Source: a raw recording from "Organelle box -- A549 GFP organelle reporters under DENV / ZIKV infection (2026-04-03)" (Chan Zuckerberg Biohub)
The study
Live A549 human lung adenocarcinoma cells, each well carrying one GFP-tagged organelle marker, were imaged in 3D every 6 h on a spinning-disk confocal, either uninfected (two replicate wells), dengue-infected or Zika-infected.

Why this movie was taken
It is one of 8 fields from the dengue-infected well C4 with the RPL36 marker, part of a systematic collection for comparing organelle markers with and without virus; it was not chosen for what it shows. Left: GFP-tagged RPL36, a ribosome marker, as a maximum projection that may not span the cells' whole depth (gamma 0.7, reduced size; the brightest parts can saturate). Right: the same field in label-free phase, one plane. No channel reports which cells are infected. There are only 4 frames, at 0, 6, 12 and 18 h after the first; filming began a few hours after virus was added, exact delay and dose not given. Scale 0.352 µm per pixel. Cells can move, divide or detach unseen between frames. Contrast is fixed; bleaching, drift and focus are uncorrected. Fields of one well may overlap and are not independent replicates.

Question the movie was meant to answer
Do the distribution or brightness of the ribosome marker, or the shape and number of cells, change over 18 h in a dengue-exposed well, and how does this compare with uninfected and Zika wells?

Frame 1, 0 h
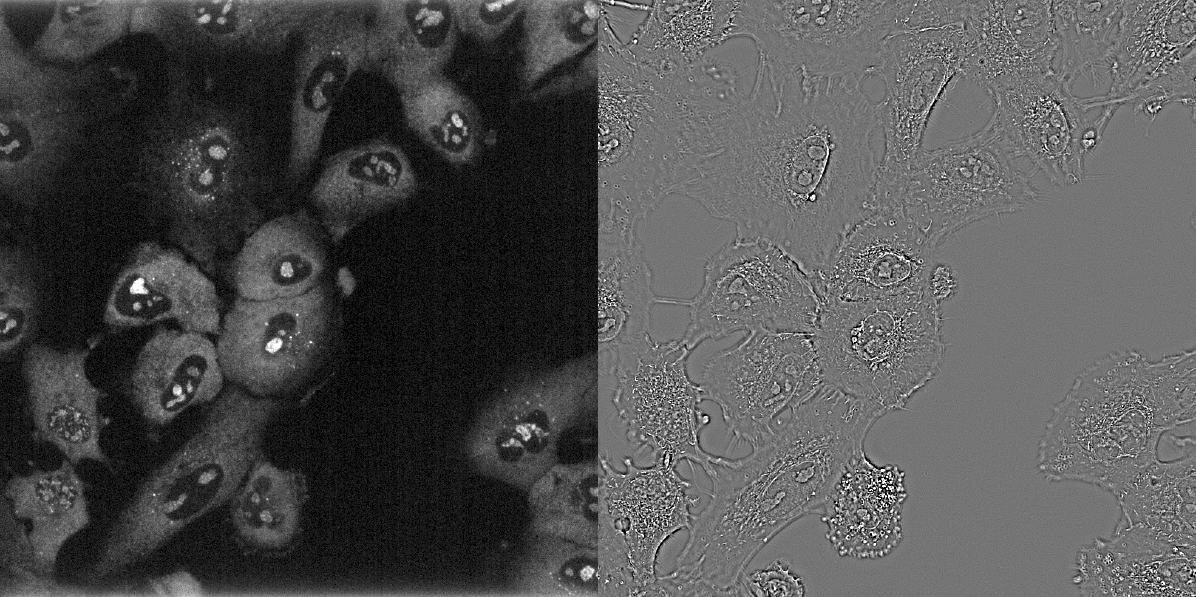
RPL36 marks both ends of the ribosome supply route in these A549 lung epithelial cells, so ribosome assembly looks intact, although a still pattern cannot show its rate. RPL36 belongs to the large ribosomal subunit: it is made in the cytoplasm, imported into the nucleus, assembled with ribosomal RNA in nucleoli, then exported in pre-60S subunits to join translating ribosomes. It is concentrated in a few compact nucleoli, sparse in the surrounding nucleoplasm, and spread through the cytoplasm. Some cells also carry small RPL36-bright puncta near the nucleus, perhaps lysosomes or aggregates.

Dengue virus has a positive-strand RNA genome that host ribosomes translate at the endoplasmic reticulum. In other work its capsid protein reaches nucleoli [PMC11926096] and host translation is repressed, in A549 cells too [PMC5225315]. The experiment asks whether ribosome distribution, abundance or cell health shifts as infection proceeds.

For now most cells are spread and attached, leaving about a quarter of the field uncovered, without widespread rounding or loss. Two neighbouring cells of similar size have nuclei filled with many small RPL36 foci. They are probably sisters just out of mitosis, rebuilding nucleoli from prenucleolar bodies; nucleolar stress is an alternative. One compact, granular cell, on the far side of an elongated cell from them, may be stressed or poorly spread. Infection status cannot be read from any of these features.

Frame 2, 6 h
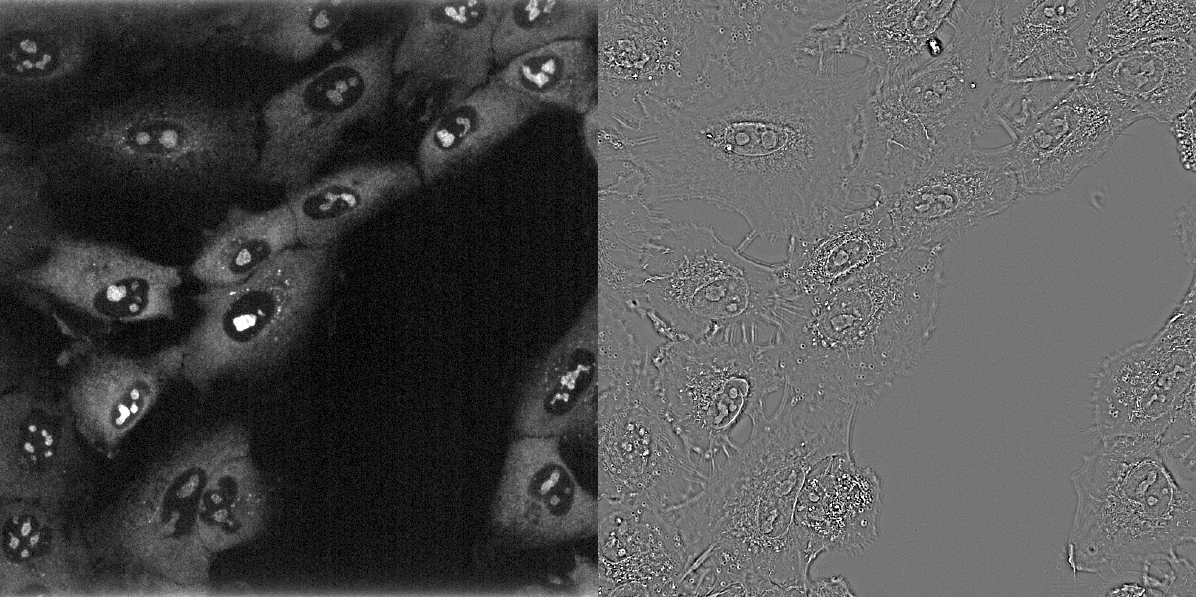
The two probable sister cells have consolidated their nucleoli: the many fine RPL36 foci at 0 h are now about five or six compact bodies in each nucleus, set in clearer nucleoplasm. This supports the post-mitotic reading, in which prenucleolar material gathers at active ribosomal DNA and small nucleoli fuse, though recovery from transient nucleolar stress remains possible. Their cytoplasmic RPL36 signal has fallen about fourfold, probably because the cells flattened and thinned rather than lost ribosomes; the upper cell of the central pair shows no such drop, so bleaching does not explain it.

The other cells keep bright nucleoli and cytoplasmic RPL36, so ribosome production shows no general collapse. In the central pair the upper cell has elongated and the lower has spread. The lower cell's main nucleolus has grown from about 21 to 33 µm² in projection, with more obvious perinuclear puncta. In the large cell above, puncta are dimmer and fewer but still ring the nucleus, a difference that focus could produce.

The compact granular cell has survived beside its elongated neighbour, with a lobed nucleus but still granular. Cells have shifted and stretched along the open area without filling it, and nothing here separates a dengue effect from normal growth.

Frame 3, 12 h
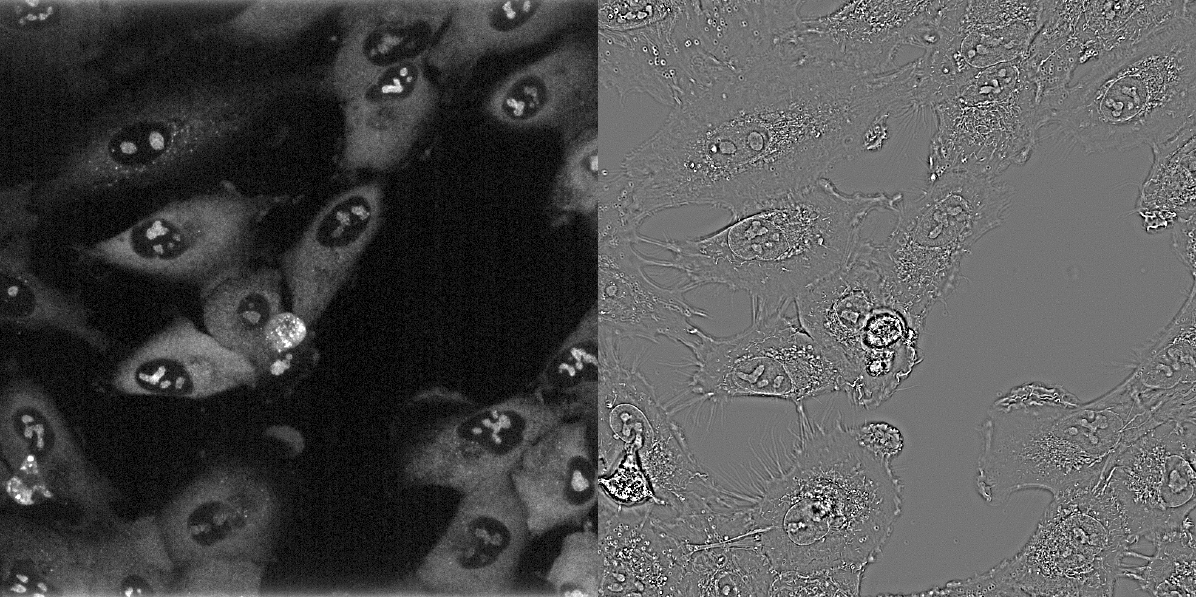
At least two cells now appear to have died. Beside the central pair's position, a cell has collapsed into a rounded body packed with bright RPL36 clumps, with smaller fragments alongside. It is probably the lower partner, since its large bright nucleolus is gone and one cell with a modest nucleolus remains. At about 14 µm, clumped and fragmented, the body fits apoptosis better than mitotic rounding. Its brightness probably reflects ribosomes concentrated by shrinkage, not more synthesis. A second shrunken, bright cell lies at the lower left, its origin unseen.

The surviving neighbours keep compact or lobed nucleoli and cytoplasmic RPL36, so ribosome assembly has not visibly failed. Puncta around the nucleus of the large upper cell are distinct again, so their dimming at 6 h was not lasting and may have been focus. Cells along the open area have separated and moved.

The compact granular cell has probably survived and spread: in its place lies a broad, flat cell with coarse granules clustered over its nucleus and RPL36 puncta on the same side. The identity is uncertain because its elongated neighbour has moved away or out of view.

Dengue can kill A549 cells, but background death is possible; the uninfected wells must decide.

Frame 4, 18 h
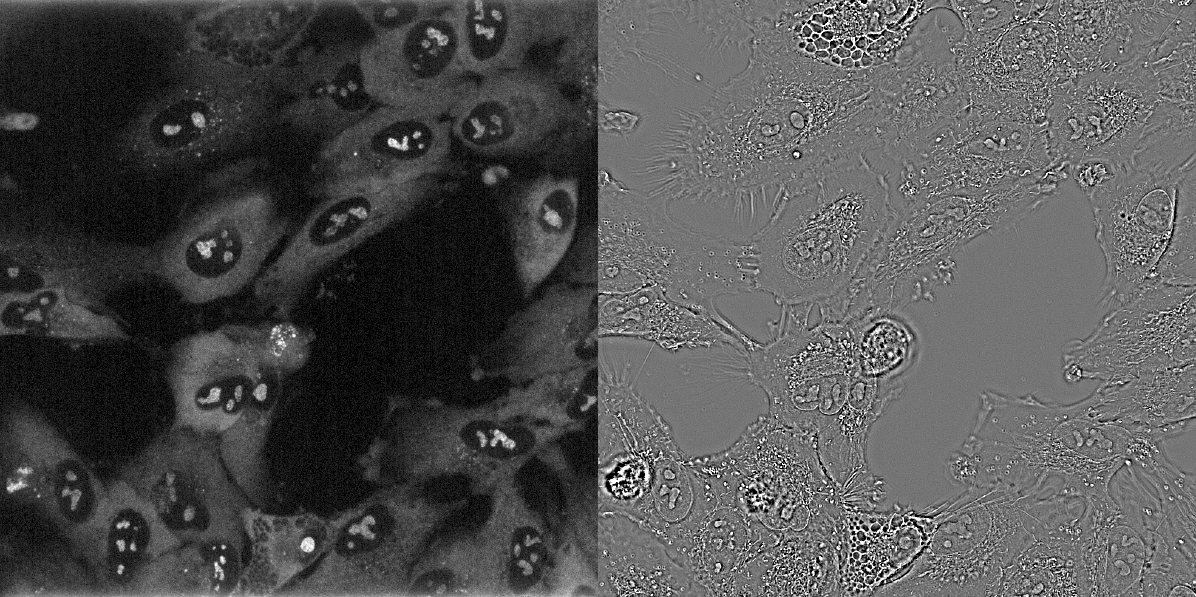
Two cells are now packed with vacuoles mostly 2–3 µm across, a state not evident in this field at 12 h. One sits at the upper edge and one at the lower edge; phase shows a honeycomb of compartments that exclude RPL36, so ribosomes are confined to the cytoplasm between them. In the lower cell RPL36 forms one bright, rounded nucleolus, and the nucleoplasm around it is less cleared than in its neighbours, suggesting disturbed nuclear retention or exclusion. Swollen ER or endolysosomes are likely sources. In other work Zika-infected cells form massive vacuoles traced to the ER [PMC7697661], but other stresses can do the same, and these cells may have moved into view.

The dead body beside the former central pair is still attached, but has swollen in phase from about 14 to 18 µm, with RPL36 reduced to a cluster of specks in a dimmer remainder, probably as membranes fail and protein leaks or degrades. The lower-left dead cell also persists, and the spread cell with coarse granules over its nucleus is still alive nearby.

Most cells keep bright, lobed nucleoli and cytoplasmic RPL36, and more of them now crowd the lower edge, while uncovered area has shrunk from about 19% to 13% of the field. Damage is therefore confined to individual cells; linking it to dengue needs the uninfected and Zika wells.

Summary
Ribosome production links nucleus and cytoplasm: RPL36 enters the nucleus, joins large-subunit precursors in nucleoli and returns to the cytoplasm for translation. Dengue virus depends on those cytoplasmic ribosomes to translate its genome. At 0 h, most A549 cells were spread, with compact nucleoli and cytoplasmic RPL36. Two adjacent cells, probably recent sisters, had many fine nuclear foci; by 6 h these had become a few larger nucleoli, consistent with rebuilding after mitosis. At 12 h, a cell beside the central pair's position had collapsed into a rounded, fragmented body about 14 µm across with concentrated RPL36, probably an apoptotic partner from that pair, and another shrunken body lay at the lower left. By 18 h, the first body had swollen and its RPL36 had reduced to specks, and two heavily vacuolated cells were present at the upper and lower edges. Most cells kept bright nucleoli and cytoplasmic RPL36 as they moved and partly closed the open area, so damage stayed local while ribosome distribution persisted in the majority.

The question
This movie answers it partly. Across all four frames, most cells show no obvious shared redistribution or loss of RPL36; mean signal over the cell-covered area stays within about 10%, though this mixes thickness, focus and bleaching. Individual cells do change: the probable sisters' nucleoli consolidate between 0 and 6 h, dead cells appear at 12 h, and vacuolated cells at 18 h. Movement across the field edges and unseen divisions prevent a reliable trend in number. Other fields give a limited comparison. Uncovered area falls from about 25% to 13% here and to about 10% in a second dengue field, but to 1% or less in three uninfected fields and one Zika field. The second dengue field also has a honeycomb-vacuolated cell at 12 h and three at 18 h; none is evident in the uninfected or Zika fields, although the Zika field has one bright, shrunken body. Compact nucleoli and cytoplasmic RPL36 persist in all of them. Vacuolation and slower closure therefore go with the dengue well, but this is one well, its fields may overlap, starting density differs and infected cells are unmarked, so virus is not proven as the cause.

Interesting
First, the vacuolated cells at 18 h exclude RPL36 from their compartments, and recur in the second dengue field. This could be ER or endolysosomal swelling. The lower one here has a single rounded nucleolus in poorly cleared nucleoplasm, perhaps nucleolar stress, but vacuolated cells in the other field keep several nucleoli and clear nucleoplasm, so the two changes need not go together. The vacuoles are clear; their origin and any viral link are uncertain. Imaging every few minutes with ER and lysosome markers, then staining viral envelope protein or double-stranded RNA and fibrillarin, would test this.

Second, the two cells with fine foci probably show nucleoli reforming after mitosis. Confidence is moderate, since division was not seen. Tracking from mitosis with NPM1 and a chromatin marker would separate this from recovery after nucleolar stress.

Third, perinuclear RPL36 puncta persist in what is probably the same large upper cell through all four frames, dimmer and fewer at 6 h. They could be ribosomes entering lysosomes, or tag aggregates; the dip may only be focus. LAMP1 colocalization, an autophagy inhibitor and a second large-subunit marker would test this.

